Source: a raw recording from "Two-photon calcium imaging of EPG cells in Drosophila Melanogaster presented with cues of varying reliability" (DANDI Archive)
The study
The authors image EPG head-direction (compass) neurons in head-fixed Drosophila walking on an air-supported ball, with a visual stripe and/or wind as cues, and ask how cue reliability shapes the head-direction signal and how cues are combined and learned.

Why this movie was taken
It is one of several open-loop recordings, in which a bright stripe rotates around the fly regardless of its turns; nobody chose it for what it shows. Adult female, fly 65, 60D05/GCaMP7f; GCaMP7f brightens with calcium, a proxy for activity. The protocerebral bridge runs across the frame; each half maps the full circle of directions. Top: fluorescence, mean of 12 planes. Bottom: rise above each pixel's 20th percentile in this clip; leftover brain movement can also appear there. Two volumes averaged per frame, about 0.22 s apart, 0 to 29.88 s. Rotated 90 degrees, possibly mirrored, rigid in-plane motion correction, smoothed, fixed contrast; no bleaching correction; scale not recorded. Stripe speed, direction and position are not in the file. Ball heading, listed each second to 27 s, goes from 0 to 147 degrees in the first second, then stays between 138 and 270. Averaging planes hides depth.

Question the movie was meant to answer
How, if at all, does EPG activity across the bridge change over time while the stripe rotates independently of the fly's turns?

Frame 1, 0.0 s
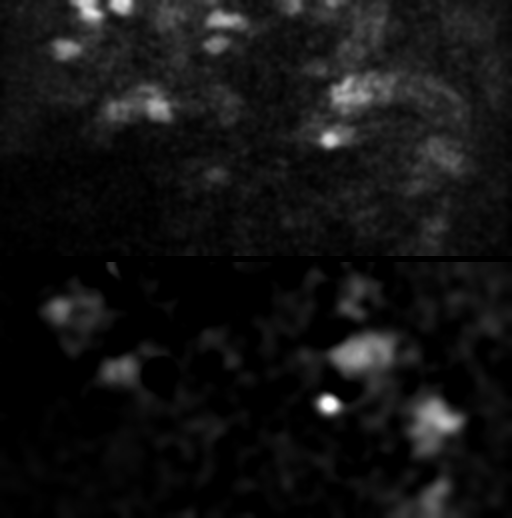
EPG neurons are the fly's compass cells. In other work, each collects input in one wedge of the ellipsoid body and sends an axon to one glomerulus of the protocerebral bridge, so a single bump on the ring appears in the bridge as one peak per half (PMC5440168, PMC9477501). Recurrent excitation and broad inhibition hold the bump together. Self-motion signals push it as the fly turns, while inhibitory ring neurons carrying visual input, through plastic synapses, can anchor it to a stripe. Here the stripe rotates whatever the fly does, setting these two signals against each other: the bump may follow the stripe, follow the turns, or do neither consistently.

At the start, calcium in the bridge is already uneven. In the half with the long arch, GCaMP7f is raised on the inner arch, near the midline. Three other rises are harder to trust: an intense spot below the arch, a patch just inside the arch's lateral limb rather than on it, and a fainter patch beyond the bridge. The same fly's other open-loop recording opens with the same arrangement, so they probably come from the brain or focus settling as the recording starts, not from a bump wrapping around. The other half has a weaker rise in its outer part, the likely partner of the arch peak; its bright inner patch shows almost none, so that brightness is mostly baseline. The round spots above the bridge are probably EPG cell bodies.

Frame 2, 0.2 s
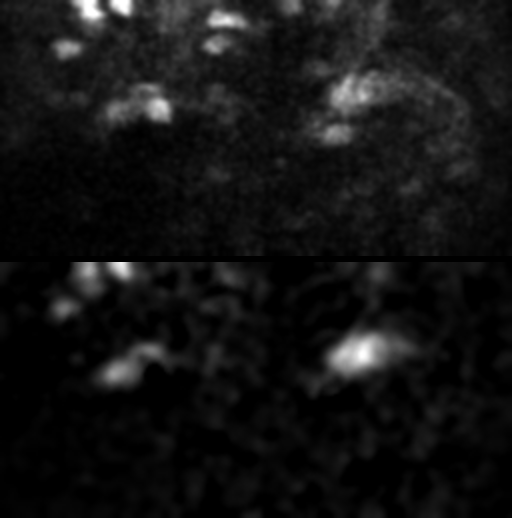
The EPG activity in the long-arch half forms one clear peak: GCaMP7f strengthens on the inner arch and spreads a little along it. The other half keeps its outer rise, which now reaches inward. In other work, the two halves repeat the compass in the same order rather than as mirror images (PMC9477501), so a peak near the midline on one side pairs with a more lateral peak on the other. This pattern fits a single bump shared by both halves.

The patch inside the lateral limb and the intense spot both vanish within 0.22 s, too fast for GCaMP7f decay, while several probable cell bodies brighten together. This fits tissue settling into focus, since the same fly's other recording loses the same patches at the same moment, so neither patch says anything about the bump. Although ball heading changes by 147 degrees in this first second, the peak stays in place so far, so no bump rotation is yet evident.

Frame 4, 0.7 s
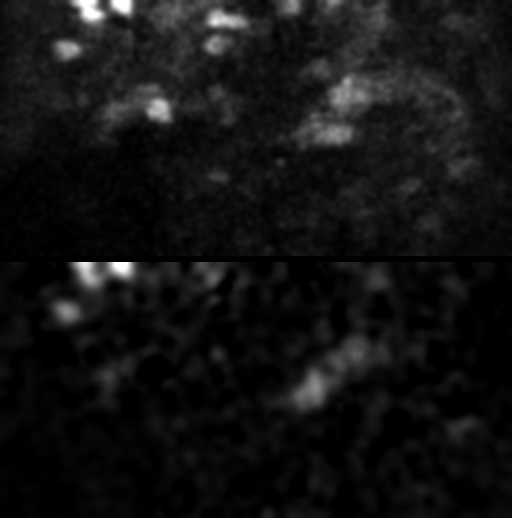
The EPG bump begins to move, shifting toward the innermost glomeruli of the long-arch half while weakening. GCaMP7f first extends a faint tail medially as the main peak holds; then, within about 0.22 s, the old peak falls to about a third and the strongest rise appears at the arch's medial end. This suggests the earlier peak was not yet at the innermost end. A faint rise at the lateral end of the same half could be the wrap-around expected from such a shift, but it is barely above background.

In the other half, the outer rise nearly disappears. Its partner peak should now move farther out, but that half's lateral end is almost as dark as background in this view, so a missing partner does not argue against rotation. The outer probable cell bodies stay bright, arguing against uniform dimming, though movement in depth could still explain some of the sudden loss. The fly's ball heading changes by 147 degrees during this first second, so self-motion could be pushing the bump; the rotating stripe could too, and its position is unknown.

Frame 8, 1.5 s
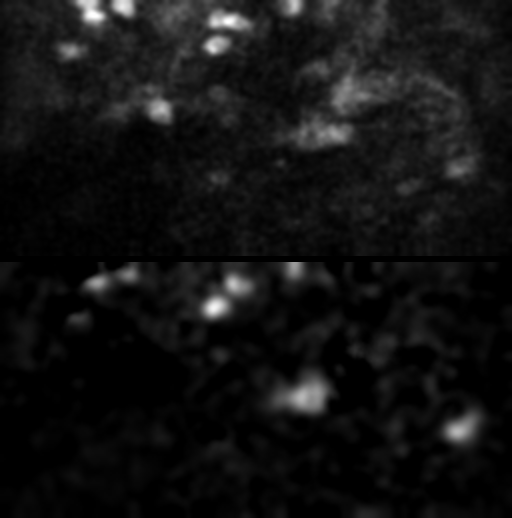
The EPG bump probably now straddles the seam of the bridge's compass map. In the long-arch half, the trailing activity along the arch drops out by 0.9 s, leaving a compact medial peak, while GCaMP7f rises clearly at the lateral end. Both rises then persist to 1.5 s, and the medial one spreads slightly toward the midline. Because the two ends encode neighbouring directions, this supports the wrap-around that was only a hint at 0.7 s. The quick step followed by a near hold means the bump is not sweeping steadily. It accompanies a 147 degree change in ball heading within the first second, so turning is a good candidate for the push, but the stripe's position is unknown.

Among the probable cell bodies, the outer group fades as a more medial pair brightens gradually, perhaps as different EPG neurons become active. These opposite changes argue against uniform dimming, though not against tissue shifting in depth. The other half loses its outer rise and shows no partner peak; the partner should lie at its lateral end, which is barely visible here, so the coordinated rotation can be neither confirmed nor excluded.

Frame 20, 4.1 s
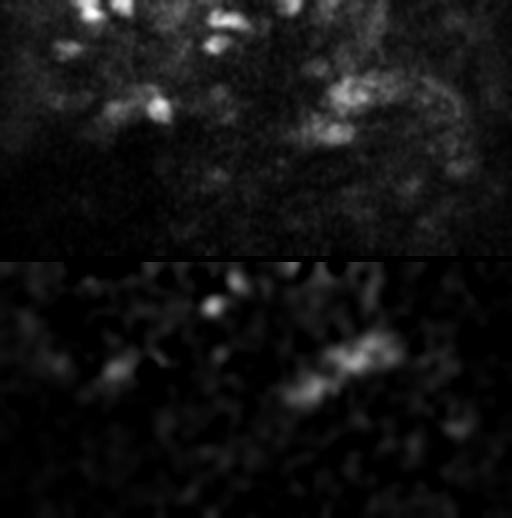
The EPG bump first weakens in place, then returns from the seam of the compass map toward the inner arch. From 1.5 to 3.7 s GCaMP7f stays raised at the medial end of the long-arch half but declines, and the lateral rise falls by more than half by about 2.8 s. The bump therefore straddles the seam less, with little net shift of the medial peak. Part of the weakening may be brain movement, since the bright baseline spot shifts slightly between 2 and 3.3 s.

Within the last 0.4 s, activity spreads from the medial end back onto the inner arch, which becomes the stronger site. A patch in the other half rises at the same time, resembling the arrangement at 0.2 s. This joint return supports one bump shared by both halves. The medial probable cell bodies stay active without a comparable jump, making movement alone less likely. Ball heading has been turning back, from 183 degrees at 2 s to 157 at 4 s, and the bump moves back the way it came, as self-motion input would predict. Holding and then returning does not look like steady stripe tracking, although a stripe influence cannot be excluded.

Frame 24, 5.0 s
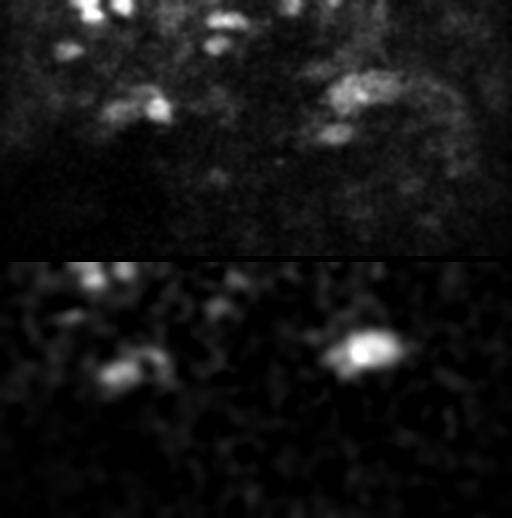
The EPG bump completes its move onto the inner arch and strengthens there, with one activity peak replacing another. In the long-arch half, GCaMP7f at the old medial site fades by 4.8 s while the inner arch brightens into the strongest, most compact peak so far, then nearly holds its position. This reciprocal change is what recurrent excitation and broad inhibition would produce when new input favours a neighbouring direction, although GCaMP7f decay probably stretches the overlap.

The partner patch in the other half strengthens in step, making a single bump shared by both halves more convincing. Its activity also extends toward the midline by 5.0 s, the direction expected from the repeated map, though the arc around the bright baseline spot could be brain movement. The medial probable cell bodies dim while the outer group brightens late, roughly reversing the exchange at 1.5 s; this fits a return to an earlier set of EPG neurons. The near hold afterward still shows no steady sweep with the stripe.

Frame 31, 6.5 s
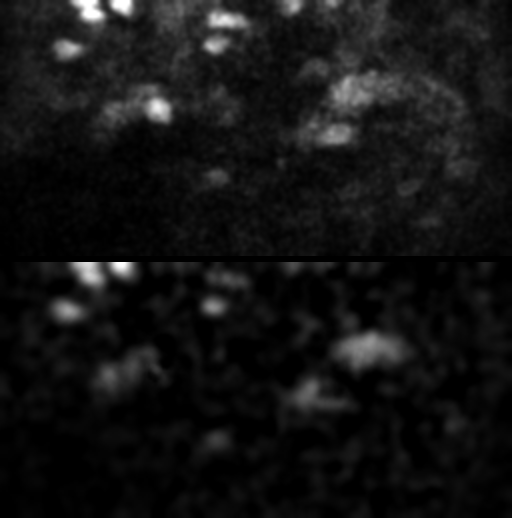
The EPG bump holds its direction for more than a second, then weakens in both halves of the bridge, possibly as the start of another shift toward the seam. GCaMP7f on the inner arch stays strong until about 6.1 s, then halves by 6.5 s without sliding along the arch. The partner patch is at its strongest at 6.1 s, leaning toward the midline, and fades with the arch over the last 0.4 s, as expected if both report one population of EPG neurons losing drive.

As this peak fades, a weak rise emerges near the medial end by 6.3 s and is clearer at 6.5 s. It could be a competing bump location gaining input, but the old peak is still stronger, and the lateral end shows only a trace of the matching wrap-around. Ball heading has begun to climb again, from 138 degrees at 5 s to 161 at 6 s, opposite to the turn that accompanied the last move onto the arch, so turning may be pushing the bump back toward the seam. The outer probable cell bodies stay bright or brighten, arguing against uniform dimming. However, several separate spots also brighten at 6.5 s, including streaky signal along the intense spot below the arch, so movement in depth may contribute.

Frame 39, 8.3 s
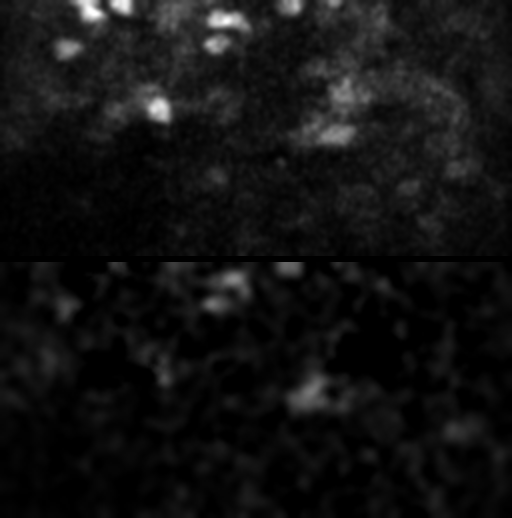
The EPG bump gives up the inner arch and returns to the seam of the compass map while the fly turns: ball heading climbs from 161 degrees at 6 s to about 228 at 7 and 8 s. This is the direction of turning that fits an arch-to-seam push, since turning back had accompanied the move onto the arch. In the long-arch half, the medial rise seen at 6.5 s mostly persists, GCaMP7f appears at the lateral end by 6.8 s, and the inner arch fades, reaching its low baseline by 8.1 s. The two ends, which encode neighbouring directions, stay raised.

The handover is not clean: around 7.4 s weak activity spreads along the arch while the partner patch concentrates toward the midline, perhaps a brief excursion the other way, or movement in depth. By 8.1 s the partner is nearly gone; at the seam it should sit at that half's lateral end, which is barely visible here.

Outer probable cell bodies fade as the medial pair strengthens slightly, repeating the exchange at 1.5 s and suggesting that distinct EPG groups serve the two positions. Alternation between two favoured directions still does not resemble steady stripe tracking.

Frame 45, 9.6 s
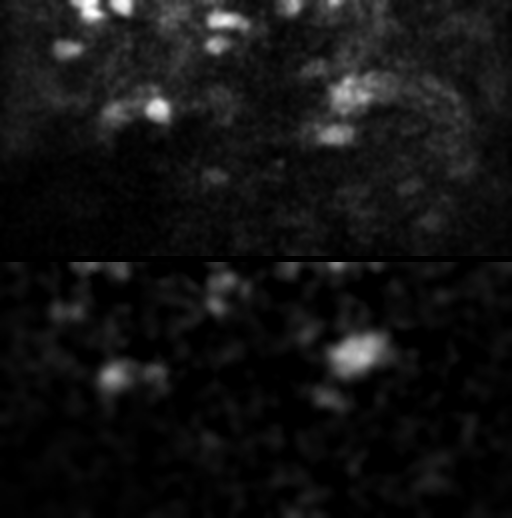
The EPG bump repeats its earlier move from the seam of the compass map to the inner arch, after first losing strength in place. In the long-arch half, the lateral rise falls to near background by 8.5 s and the medial one drops by about a third by 8.9 s. GCaMP7f then spans the medial end and inner arch at 9.4 s, and by 9.6 s the arch holds a strong, compact peak beside a medial remnant. A bump this weak probably suppresses rival directions less, so modest new input could displace it before recurrent excitation rebuilds it.

The partner patch in the other half rises sharply at the same time, again supporting one shared bump, while the medial probable cell bodies dim slightly and the outer ones begin to brighten. Ball heading turns back meanwhile, from 227 degrees at 8 s to 209 at 9 s and 182 at 10 s. The previous return to the arch also came as heading fell, so the fly's own turning is a good candidate for the input that moves the bump; the stripe's position is unknown.

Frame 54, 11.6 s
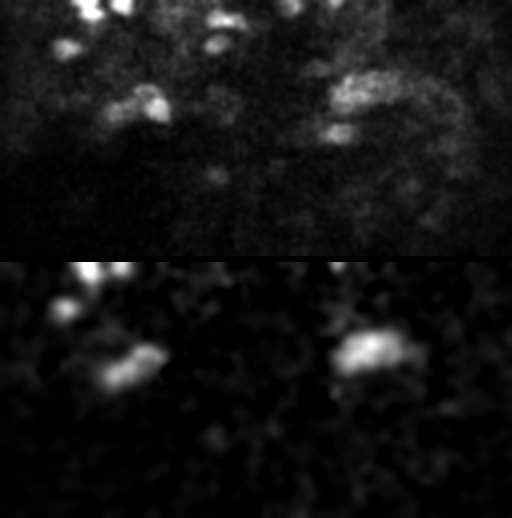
The EPG bump settles on the inner arch, then edges farther from the seam of the compass map. In the long-arch half, the medial remnant is gone by about 10 s, probably through inhibition from the stronger peak plus GCaMP7f decay. The peak then mostly holds, with its lateral shoulder stronger from about 10.5 s and again at 11.6 s. The partner patch extends gradually toward the midline from about 10.3 s, most clearly at 11.6 s. A repeated map predicts these paired directions, and ball heading keeps falling, from 182 degrees at 10 s to 176 at 11 s, in the sense that accompanied the last move onto the arch. This fits a small coordinated rotation driven by turning, though each outer edge advances more than its trailing edge retreats, so broadening also fits. Probable cell bodies stay in place, arguing against a sideways brain shift; depth movement could still affect the arc beside the bright baseline spot.

The outer cell bodies brighten steadily as the medial pair's rise fades, again matching the inner-arch position. About 2 s after arriving, the bump is still strong, whereas last time it was fading, so the visits are not simple repeats.

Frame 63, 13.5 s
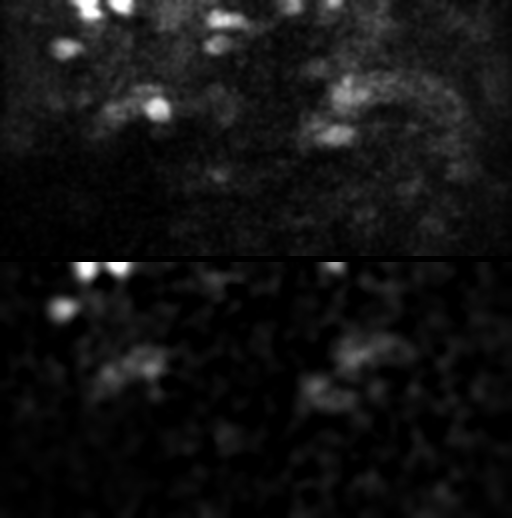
The EPG bump moves a little farther from the seam, then abruptly loses strength and begins to give way to a site near it. From 12.4 to 13.1 s the partner patch brightens strongly on its midline side while the arch peak gains on its lateral side, the paired shift a repeated map predicts. The widening at 11.6 s was therefore followed by a longer one, making a small rotation more likely than a fluctuation. It comes with ball heading low, 161 degrees at 12 s.

In the long-arch half, GCaMP7f peaks around 12.6 s, weakens by 13.1 s and drops steeply by 13.5 s, when a weak rise appears at the medial end. The partner patch fades in the same last steps, so drive is probably falling across one shared bump. Neither rise clearly dominates, and the lateral end gives no convincing wrap-around, so the handover is incomplete. Heading has stopped falling, reaching 166 degrees at 13 s, but its change is still small.

Outer probable cell bodies stay bright, arguing against uniform dimming; their calcium may lag behind that in the axon terminals. Movement in depth could still contribute.

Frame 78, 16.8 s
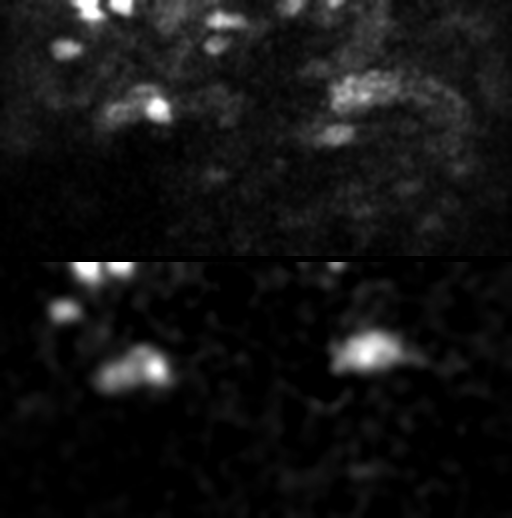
The EPG bump does not complete its handover to the seam of the compass map; it rebuilds on the inner arch instead. At 14.0 s the medial site of the long-arch half exceeds the weak arch peak, while the partner patch is almost gone. The arch takes over by 14.6 s and is strong by 15.3 s as the medial rise fades, a reversal expected if recurrent excitation and broad inhibition amplify whichever site gains a small advantage.

The peak then strengthens slightly on its outer side, while the partner's strongest activity moves from its outer part toward the midline by 16.8 s. This paired displacement suggests a small rotation. The bright baseline spot also gains calcium signal from about 15.5 s while barely moving, so sideways brain movement does not explain its rise, though depth movement could. Outer probable cell bodies dip around 14.6 s, then recover after the arch, consistent with lagging calcium.

This return is not explained by turning as listed: ball heading stays between 189 and 193 degrees from 14 to 17 s. Brief turns between the one-second readings, drift of the compass, or a stripe influence could each account for it.

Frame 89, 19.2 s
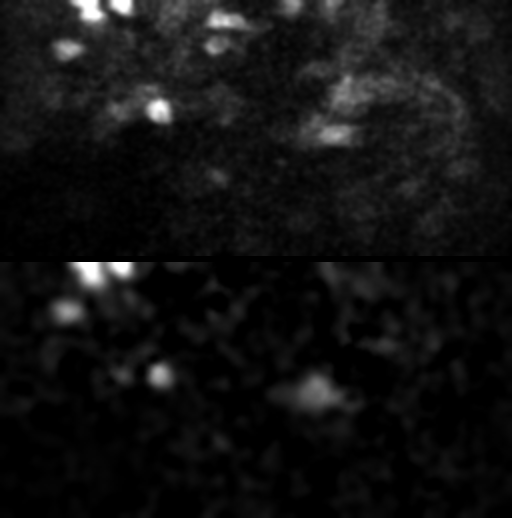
The EPG bump takes a further step away from the seam, holds there, then collapses as activity appears at the medial end of the long-arch half. At 17.0 s the partner patch brightens by more than half on its midline side while the arch peak gains on its outer side, and both keep this position to about 18.3 s. The small rotation suggested at 16.8 s thus becomes a held displacement, the predicted paired shift across the repeated map. It spans the fall in ball heading from 193 degrees at 17 s to 153 at 18 s.

The shift reverses by 18.5 to 18.8 s as the arch weakens, and at 19.2 s the arch is near background while the medial rise, still weak, becomes the main peak of that half. Heading is climbing again, to 182 degrees at 19 s, so turning back probably moves the bump toward the seam; fading probably also weakens its inhibition of rival directions.

The partner patch strengthens and fades alongside the arch, supporting one shared bump. Only the bright baseline spot stays raised, so no partner for the medial peak is clear, and the lateral end shows no wrap-around. Depth movement may exaggerate the rapid loss, although the outer probable cell bodies largely stay bright. Holding for about 4 s, then relocating, still argues against smooth stripe tracking.

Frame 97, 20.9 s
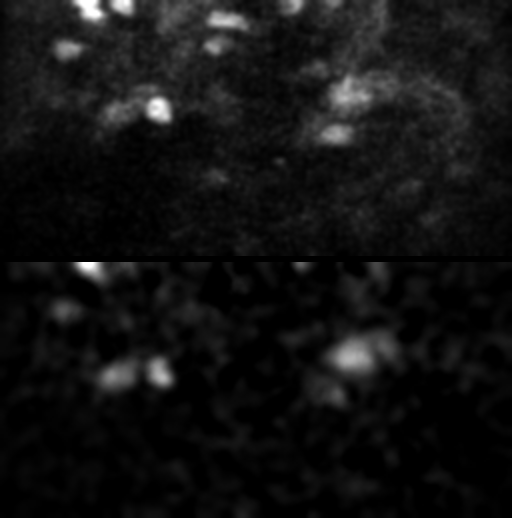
The EPG bump returns from near the seam of the compass map to the inner arch, in a handover rather than a smooth slide. In the long-arch half, the medial rise holds until 20.1 s, when faint activity extends toward the arch. By 20.3 s two separate sites are active; the arch leads by 20.7 s and dominates at 20.9 s beside a fading medial remnant. New input probably favours the arch, recurrent excitation builds it and inhibition suppresses the old site, though slow GCaMP7f decay lengthens the overlap.

The partner patch is absent until after 20.3 s, then rises by 20.9 s, again supporting one shared bump. The bright baseline spot stays raised throughout, so it does not distinguish the two positions. Outer probable cell bodies fade during the medial stay and have only begun to recover, consistent with lagging calcium.

Ball heading climbs from 182 degrees at 19 s to 216 at 20 s during the stay at the seam, then eases to 205 at 21 s as the arch takes over. As at 7 to 10 s, the seam goes with higher heading and the arch returns as heading falls, which favours turning as the input, although the stripe's position is unknown.

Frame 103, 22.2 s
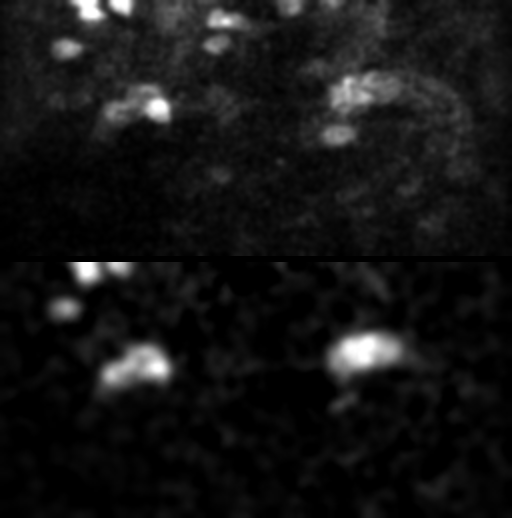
The EPG bump finishes consolidating on the inner arch after a delay of about 0.7 s in which the old site stays active. In the long-arch half, the medial remnant, which the last note called fading, persists from 20.9 to 21.6 s and even strengthens at 21.2 s, so slow GCaMP7f decay alone does not explain it; some input probably still reaches that direction, though slight movement of the adjoining intense spot could add to it. From 21.8 s the remnant shrinks as the arch peak grows strong and widens laterally, as expected once recurrent excitation builds one site enough for broad inhibition to silence its rival.

The partner patch waits too, then strengthens and extends toward the midline from 21.8 s, again supporting one shared bump. Outer probable cell bodies brighten steadily, consistent with the same EPG group being recruited. The paired extension matches those at 11.6 s and 17.0 s and comes as ball heading falls from 205 degrees at 21 s to 182 at 22 s, so a small rotation pushed by turning is plausible, though broadening would look similar.

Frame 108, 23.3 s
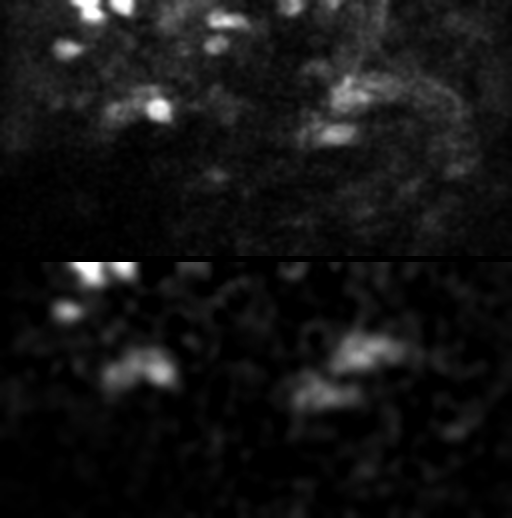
The EPG bump peaks on the inner arch, then loses strength there as a second site emerges near the seam of the compass map. In the long-arch half, GCaMP7f is strongest from 22.2 to 22.7 s, and at 22.7 s the arch's outer shoulder and the partner's midline side both gain, extending the paired shift seen at 22.2 s. The arch eases by 22.9 s and falls more steeply afterward; the medial rise appears at 23.1 s and is clear by 23.3 s, with a faint hint of its wrap-around partner at the lateral end. The arch peak does not slide toward this site, so falling drive probably weakens its inhibition of a rival direction. The medial rise extends past the intense spot toward the midline, so movement of that spot alone is unlikely to explain it.

The other half's patch fades in step, as one shared bump predicts, while the outer probable cell bodies stay bright, arguing against uniform dimming. Ball heading has turned from falling to rising, 182 degrees at 22 s and 194 at 23 s, and earlier moves toward the seam at about 7 and 19 s also came with rising heading. Turning is thus the likelier push, although this rise is still small.

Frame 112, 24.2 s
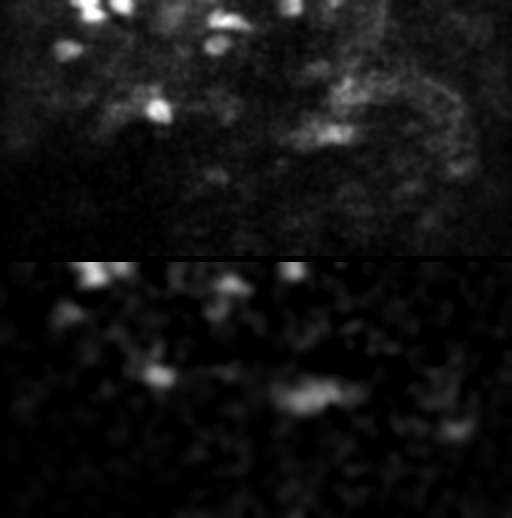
The EPG bump completes its handover to the seam of the compass map, and the medial site takes over mainly because the inner arch loses activity. In the long-arch half, GCaMP7f on the arch declines through 23.8 s and is gone by 24.2 s, a stepwise fade compatible with lost drive plus indicator decay. The medial rise strengthens only modestly by 23.6 s, then holds and extends a little toward the midline. The lateral end becomes clearly active at 24.0 and 24.2 s, so the wrap-around missing from the 13.5 and 19.2 s departures returns, again supporting one bump spanning neighbouring directions.

The other half loses its outer patch by 24.0 s, keeping only the bright baseline spot; its partner should now lie at the lateral end of that half, which is barely visible here. Outer probable cell bodies dim as the medial pair and another nearby soma brighten, consistent with an exchange of active EPG neurons rather than uniform dimming. Ball heading climbs from 194 degrees at 23 s to 241 at 24 s, a larger turn than those before the 13.5 and 19.2 s departures, and the bump goes farther into the seam. That match favours self-motion as the cause, but it is a correlation, and the stripe's position is unknown.

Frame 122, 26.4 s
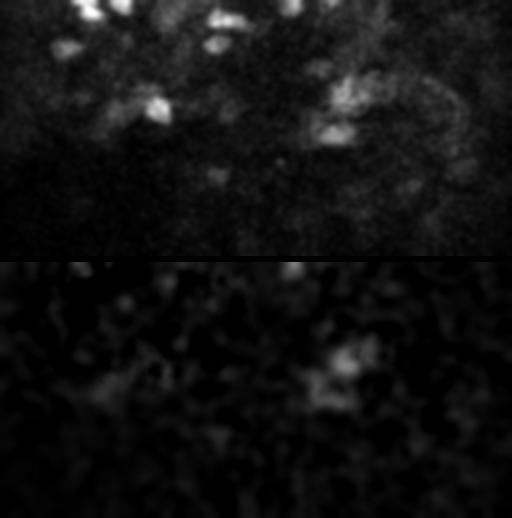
The EPG bump holds near the seam of the compass map for almost 2 s while ball heading stays high (241, 225 and 229 degrees at 24, 25 and 26 s), then begins to give way to the inner arch once more. In the long-arch half, the lateral rise weakens after about 24.4 s and the medial peak withdraws from its extension toward the midline, becoming compact by 25.3 s. The bump therefore straddles the seam less, perhaps drifting slightly toward the arch, though movement of the intense spot could contribute. Only between 26.0 and 26.4 s does the arch become the slightly stronger site, beside a medial remnant, so relocation is again mainly a jump.

A weak partner patch appears with the arch, while the outer probable cell bodies, which faded during the medial stay, have yet to recover. The bright baseline spot loses most of its rise at this handover, so it may follow the medial position after all; the faint ring left there suggests some brain movement.

The long hold fits a compass following a steady heading. The return does not: the listed heading shows no matching turn back, so a quick turn between readings, another input, or competition within a weak bump could explain it.

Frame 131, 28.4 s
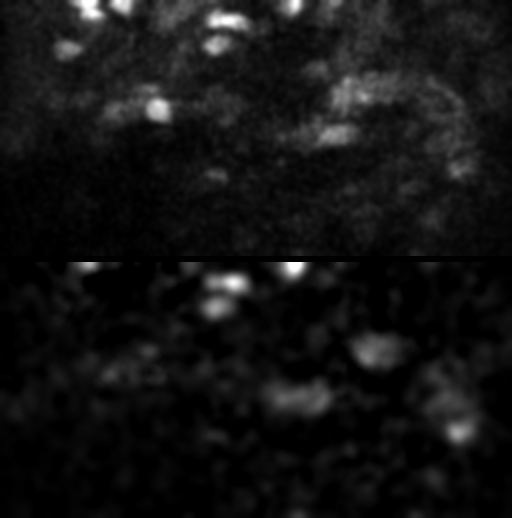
The EPG bump abandons the inner arch almost as soon as it arrives, settles back at the seam of the compass map, then starts to share activity with the arch again. In the long-arch half, the arch and its partner patch rise at 26.6 s to only about half their earlier strength, but the partner is nearly gone and the arch reduced by 27.0 s, as the medial and lateral ends rise. By 27.5 s these ends dominate and the medial probable cell bodies brighten, supporting a real exchange of active EPG neurons. Ball heading climbs from 229 degrees at 26 s to 270 at 27 s, its highest listed value, and a turn in this sense has usually gone with a move toward the seam.

From 27.9 s the arch regains some activity, but at 28.1 s the lateral end becomes the strongest site, and at 28.4 s its rise spreads up the arch. The bump is therefore probably moving on across the wrap-around, from the medial end to the lateral end, or broadening there. A separate arch peak lies farther out than before at 28.4 s while both ends stay active, so inhibition has probably not yet settled the competition, though GCaMP7f decay and depth movement could add overlap. The partner patch stays weak.

